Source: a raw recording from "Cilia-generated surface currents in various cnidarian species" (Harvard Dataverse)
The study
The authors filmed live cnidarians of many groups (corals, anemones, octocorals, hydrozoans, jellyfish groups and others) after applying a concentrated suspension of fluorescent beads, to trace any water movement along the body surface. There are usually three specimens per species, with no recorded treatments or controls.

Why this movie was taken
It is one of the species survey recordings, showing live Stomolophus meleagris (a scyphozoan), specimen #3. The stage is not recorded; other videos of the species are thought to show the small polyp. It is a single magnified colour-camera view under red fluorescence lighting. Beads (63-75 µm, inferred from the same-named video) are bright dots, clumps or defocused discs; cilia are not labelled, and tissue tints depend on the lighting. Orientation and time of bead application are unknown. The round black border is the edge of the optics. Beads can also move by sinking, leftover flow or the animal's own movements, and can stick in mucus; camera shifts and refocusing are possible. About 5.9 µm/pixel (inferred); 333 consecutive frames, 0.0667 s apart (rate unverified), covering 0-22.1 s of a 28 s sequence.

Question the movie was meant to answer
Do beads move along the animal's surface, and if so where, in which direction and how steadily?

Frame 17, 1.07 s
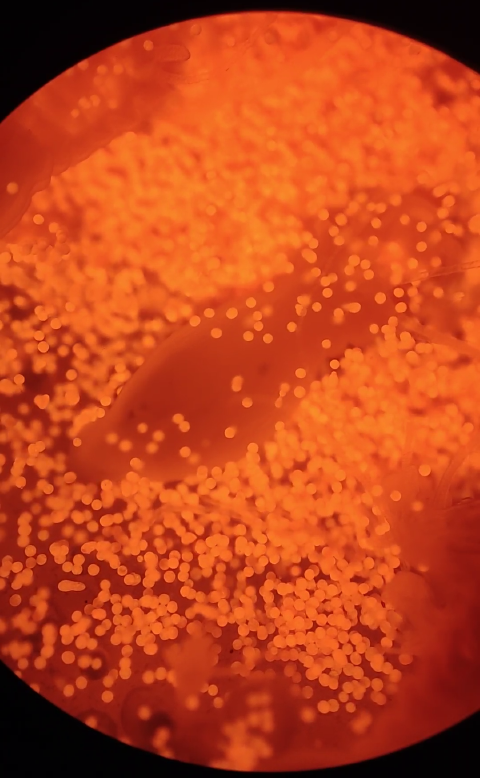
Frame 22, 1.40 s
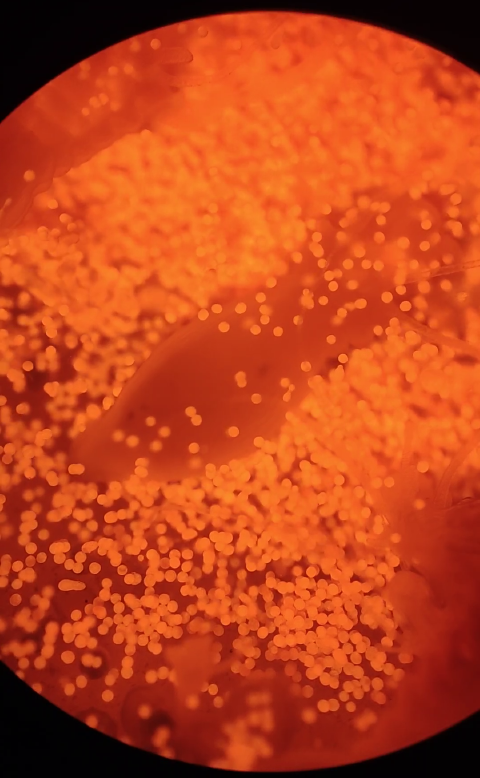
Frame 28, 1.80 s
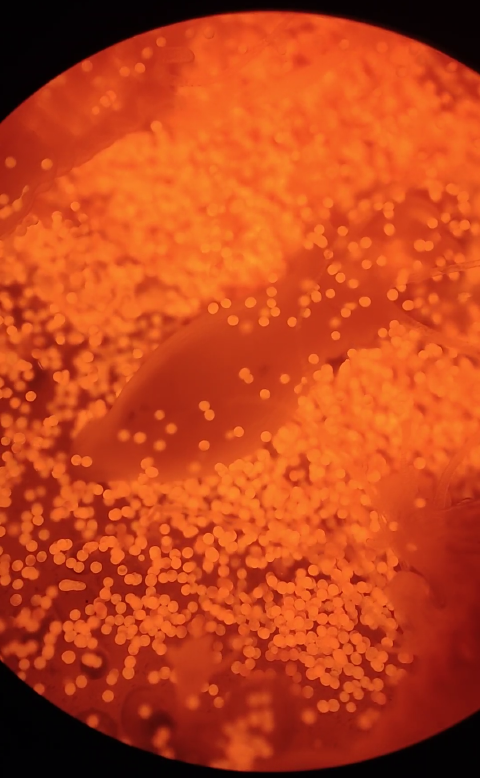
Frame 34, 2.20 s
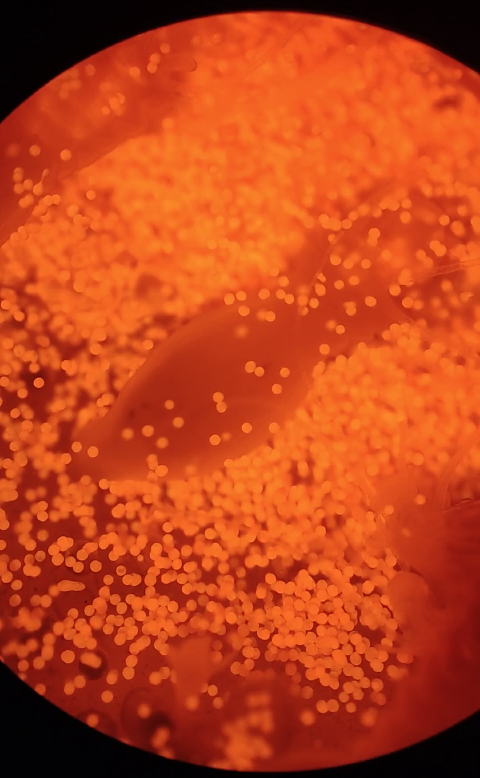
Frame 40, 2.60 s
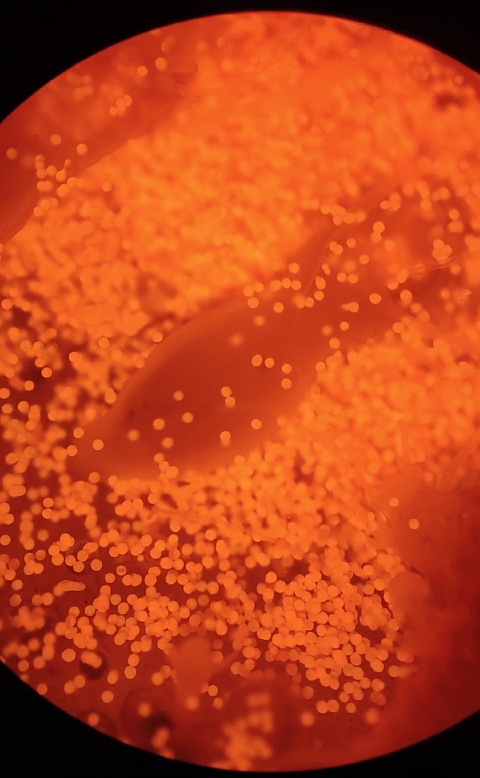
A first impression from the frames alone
A fine strand, close to a millimetre long, lies across the settled beads, kinks, then disappears. The notes do not describe this structure. Hints of a streak show from about 1-2.5 s. By 7.5-8.8 s a thin, nearly straight line is clear against the settled beads. At about 14.5-15.8 s part of it looks thicker and wavy or doubled, and by about 18 s it can hardly be found. It points toward the third polyp, so it may be an extended tentacle of that animal reaching under or beside its neighbour and then crumpling or withdrawing. A mucus thread that slackens is the main alternative. If it is a tentacle, the polyps are touching or sampling the bead bank far from their bodies, and one animal's reach overlaps another's flow field. Length is estimated from bead size; identity is a guess.

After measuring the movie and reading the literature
Jellyfish polyp's long thin tentacle shifts suddenly
In one recording, the faint line across the settled beads is a strand about 1.7 mm long, most likely a tentacle of the polyp at the field edge, that bows sideways within about half a second and then becomes hard to see but can still be picked up by subtracting frames.

Jellyfish polyps feed with thin, extensible tentacles, and here three polyps sit close together while tracer beads settle between them. The first reader saw a faint line on the lower bead bank that seemed to kink and vanish.

What counts against the larger story comes first. I had thought the movement began near the third polyp; after correcting for its strength, the near and far halves started together within one frame, so nothing shows a drive from the base. The strand is not confirmed before frame 114 (0 of 2 windows), and its late path passes in only 5 of 8 windows. Its root is hidden. Contact with the neighbour, particle sampling and interference with its flow were not shown.

The line itself is real. It shows in single raw frames from 114 to 218, so averaging or subtraction did not create it, and its hand-set path beats all shifted copies in 7 of 7 windows from 114 to 198. It runs about 290 pixels, or 1.7 mm at the inferred scale, from beside the first polyp's stalk margin to the lower lobes of the third polyp.

Its one large movement starts at frames 203-204: it bows sideways by about 0.19 mm in roughly half a second. The view does not move, and settled beads in the bank and corridor stay put. Drifting beads show no common jolt, although too few lay near the strand to exclude a very local flow. Smaller movements follow. Later the strand is hard to see among beads of similar brightness, with brightness and focus drifting, yet movement still traces a curved path ending near the third polyp. The far tip is unresolved, and the excerpt stops before the recording does, so its end is unknown.

A tentacle of the third polyp is the best explanation, about 80%. Rows of dark dots resemble stinging-cell batteries, though wrinkles would look similar. The sister take of the same specimen, 1 of 3 movies opened, has a similar strand across the same bank in 7 of 8 windows. A mucus thread losing tension is the main rival, about 14%.

The passages read in the source paper concern flow and do not mention this. Polyp tentacles are known to be muscular and to extend and retract, as in Aurelia (PMC4524682); what is left as new is one filmed example in this species. It is ordinary tentacle behaviour, useful mainly as a reminder that nearly invisible tentacles can cross the field in bead recordings. Scale and frame rate are inferred.

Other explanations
1. Mucus thread attached at polyp 3, losing tension: about 14%. For: straight, then bowed, with the ends moving less than the middle; no base-first onset. Against: ordered rows of dots, no beads carried along it, repeated movements.
2. Stolon or outgrowth of polyp 1: about 2%. Against: sideways sweep; late path seems to leave polyp 1's margin, though the far tip is unresolved.
3. Loose fibre, or scratch: about 3%. A scratch is excluded because it moves while beads stay registered; a fibre is unlikely but not excluded.
4. Camera, focus or water jolt: about 1% as a cause of the shift. Registration steady; corridor motion about threefold v under twofold in the control patch. Of 115 candidate beads, 101 were tracked through; the drifting ones show no common jolt at 203-210, but only two tracked beads that moved lay near the strand, one of them ((537,216), 5 px, perhaps the strand itself) moving at that moment, so a very local flow is not excluded.

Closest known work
Nearest: PMC4524682 (opened by passages): polyp tentacles of Aurelia have continuous longitudinal muscle and occur extended (relaxed) or retracted. Same: an extensible, contractile polyp tentacle. Differs: anatomy, another species, no movement record.
PMC6104977 (opened): Rhizostoma luteum polyps, about 16 filiform tentacles with visible nematocyst batteries, body ~1.8 mm. Differs: no reach or behaviour.
PMC8445090 (opened): Catostylus tagi, 16 tentacles. PMC8300628 (opened): Acromitus, 13-18 tentacles. Neither passage set reports this behaviour.
PMC13111671 (source, opened): same kind of animals and beads; flow only.
PMC10808518 (opened): nothing relevant in passages found.
Left as new: only one filmed example in S. meleagris, with a provisional length and shift; tentacle extension itself is not new.

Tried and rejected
Base-to-tip movement and any propagation speed: withdrawn (a check against). Strand before frame 114: not confirmed (0 of 2). Least-cost tracing as proof: rejected. Width against polyp 3's other tentacles: profiles too cluttered. Polyp 3 twitch as trigger: no burst in crown or lower lobes at frame 204; bead-side edge mildly active at 193-205. Dragging of settled beads: none. Complete disappearance: rejected on 5 of 8 late windows. Background-subtraction as a source of the line: rejected, because it is visible in single raw frames at 114-218.

